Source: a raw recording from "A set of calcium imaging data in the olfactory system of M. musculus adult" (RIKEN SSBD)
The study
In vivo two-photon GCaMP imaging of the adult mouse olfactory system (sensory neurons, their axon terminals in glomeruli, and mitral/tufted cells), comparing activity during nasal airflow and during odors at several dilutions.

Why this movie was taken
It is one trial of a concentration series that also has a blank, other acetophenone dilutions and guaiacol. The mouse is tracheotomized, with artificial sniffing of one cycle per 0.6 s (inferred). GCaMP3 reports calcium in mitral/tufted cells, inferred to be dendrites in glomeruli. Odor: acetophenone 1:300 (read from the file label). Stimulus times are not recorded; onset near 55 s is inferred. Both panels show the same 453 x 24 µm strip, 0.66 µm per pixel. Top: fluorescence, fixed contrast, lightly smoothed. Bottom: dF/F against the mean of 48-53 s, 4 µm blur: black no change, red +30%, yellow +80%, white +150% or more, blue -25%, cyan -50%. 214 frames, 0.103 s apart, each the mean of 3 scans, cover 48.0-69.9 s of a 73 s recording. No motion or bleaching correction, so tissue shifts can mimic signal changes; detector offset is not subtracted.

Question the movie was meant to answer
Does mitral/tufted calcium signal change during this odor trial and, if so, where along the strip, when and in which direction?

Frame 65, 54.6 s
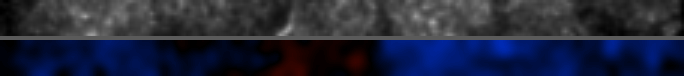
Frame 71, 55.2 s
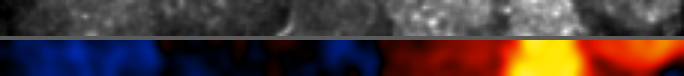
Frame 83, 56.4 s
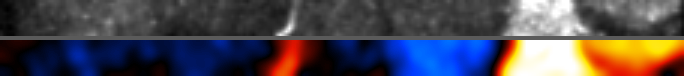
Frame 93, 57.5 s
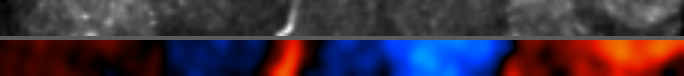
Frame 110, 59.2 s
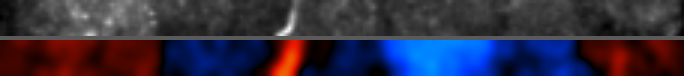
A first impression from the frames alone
The strongest glomerulus shuts off while its neighbor is still driven, then goes silent below baseline. Seen: the tuft rises about 80% at 55.2 s, is at or above +150% from 55.4 to about 56.5 s, is near +10% at 57.5 s and below baseline by 58.0 s. The outermost glomerulus keeps peaking each sniff until about 60.6 s and the thin process stays bright until 61.4 s. The fall is smooth, with no rebound at the next sniff, and no airflow rhythm returns by 69.9 s. Known: indicator decay should end at baseline, so the undershoot implies loss of ongoing activity. Inference: the sensory neurons enter depolarization block, or feedback or postsynaptic inhibition silences the tuft. The notes report the same collapse at 1:100 and a slower, sniff-stepped fall at 1:8100, which suggests that response duration, and not only amplitude, may carry concentration.

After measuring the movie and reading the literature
Strongest odor channel quits early, then falls silent
In a mouse smelling acetophenone for what looks like about six seconds, in all three dilutions viewed the brain relay unit that responds most strongly stayed bright for only about one and a half to two seconds, then dropped below its resting level and lost most of its sniff rhythm while a neighboring unit was still being driven.

What could not be tested comes first. No sensory-axon signal, drug, odor monitor or same-dose repeat was available, and this is one mouse with one trial per condition. The cause is therefore inferred.

Each glomerulus gathers one type of sensory axon and passes its signal to mitral/tufted cells. In 3 of 3 acetophenone trials, the strongest glomerulus switches on with the odor, then collapses below baseline during the odor. At 1:300 it rises at 55.1-55.2 s, falls from about 56.5 s, crosses baseline near 57.8 s and settles at -12% to -17%. Its later sniff rhythm is 8-15% of the pre-odor size in the three trials, against 82% in the blank. Meanwhile the outer neighbor keeps peaking with each sniff until 60.65 s, though it declines too, and the thin process is nearly steady. The first reader's description holds. Display clipping, frame averaging, in-plane shift and bleaching cannot have made it.

The event belongs to odor-glomerulus pairs. In guaiacol this glomerulus ramps up and lasts to odor offset, whereas two others collapse. In all, 5 of 16 excited pairs collapse below baseline, and 11 do not. Collapse does not follow response size: some of the largest guaiacol responses are sustained, and one collapsing response is small. It does go with early onset, although the outermost glomerulus starts as early and is not silenced, and the pairs are not independent.

Rapid failure or adaptation of early-responding sensory neurons fits this and the shrinking sniff peaks at 1:8100. Bulbar inhibition is almost as likely, because an adjacent glomerulus goes silent in 3 of 3 acetophenone trials after at most +10% excitation. The speed argument is limited: the decay resembles some offset decays at 1:100 and 1:300, but offset decays vary and the 1:8100 fall is slow. Nor does the undershoot identify the cause, since guaiacol produces it in the same glomerulus without early collapse.

The claim that duration carries concentration is weak: widths are 1.48, 1.58 and 2.10 s at 1:100, 1:300 and 1:8100, so only the weakest odor separates.

The kind of event is known. PMC8059884 shows input to mitral/tufted cells becoming strongly adapting as concentration rises. Lecoq et al. 2009, which I could not open, addresses peripheral adaptation at high concentration. The possible addition is the lasting loss of airflow rhythm over an 81-fold range. The source paper was not readable; the file name suggests it plots this trial.

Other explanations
1. Bulbar inhibition, feedback or lateral (about 40%; raised because of the G4 counts). For: G4 is silenced without much prior excitation in 3 of 3 acetophenone trials; G2 also loses rhythm during the odor at 1:100 and 1:300 (ratios 0.12, 0.08) without excitation. Against: PMC8059884 found little M/T suppression without glutamate suppression. G4 could also be a still more sensitive input that fails within the first sniff, or an inhibited receptor; neither is testable here.

2. Depolarization block of sensory neurons: a sub-case of the main explanation, not separable. Block in the tuft itself should keep its calcium high (inference), but calcium falls.

3. Odor ended near 56.5 s (about 3%). Against: the process, G6, G1 and guaiacol G5 stay driven to about 61.3 s, and G4 steps between 55.3 and about 61.4 s in the blank.

4. Focus or lateral shift (about 2%). Against: sub-micron in-plane shift and same timing in 3 of 3 trials. Depth movement was checked only through structure correlation.

5. The undershoot as a special mark of collapse: rejected. Guaiacol G5 is active to offset and still ends at -15% with rhythm 0.23 of pre-odor.

6. Collapse caused by high amplitude alone: rejected by (a) above.

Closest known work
Nearest opened: PMC8059884, glutamate and calcium imaging on mouse M/T dendrites. Same: sustained sniff-linked input becomes strongly adapting at higher concentration; calcium follows glutamate. Differs: 10-fold concentration range, 4 s odor in that test. What may be left as new: an 81-fold range with collapse at every dilution viewed, and a drop below baseline with loss of most airflow rhythm for about 8 s after odor offset. The passages I read do not describe this; I did not read the whole paper.

Lecoq et al. 2009, 'Peripheral adaptation codes for high odor concentration in glomeruli' (PMC6666444): not open, known by title and by a sentence in PMC4585128 that fast adaptation at high concentration in anesthetized rats is peripheral. Possibly the closest of all; it could remove the remaining novelty.

PMC4585128 (opened): 30 s odor habituates glomeruli for minutes, nerve stimulation spared. Differs in timescale.
PMC8474650 (opened): output declines over repeated pulses, input stays stable; favors a bulbar share.
PMC11908152 (opened): non-monotonic M/T responses, including acetophenone, explicitly not rapid adaptation.
PMC5890244 (opened): sister M/T cells of the M72 glomerulus, with acetophenone as a ligand; spikes, within-sniff.
PMC7335155 (opened): sensory-neuron antagonism, indirect.

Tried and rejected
Odor ending early, in-plane shift, bleaching, clipping and repeated frames as causes.

Undershoot unique to collapse: rejected by guaiacol G5.

My earlier statement that only strongly driven glomeruli collapse is withdrawn: amplitude does not predict it.

My earlier indicator-limited argument is narrowed to 2 of 3 acetophenone trials, because offset decays vary widely and 1:8100 is slow.

G1 release by G5 collapse: at 1:100 G1 rises at 56.1-56.2 s, before G5's steep fall.

Gray amplitudes were inflated by the display black level and were corrected.

Processing: each frame averages 3 scans (0.103 s), far shorter than the roughly 2 s fall, so averaging cannot create it; it blurs onsets. The 4 um blur is much smaller than G5, and the gray panel shows the same. The strip is one plane, not a projection. The 48-53 s baseline sets the zero, and pre-odor activity is included in it, so the undershoot means less than ongoing activity, not an absolute negative. The unsubtracted detector offset shrinks its percentage. The excerpt ends at 69.9 s, so recovery is not seen.

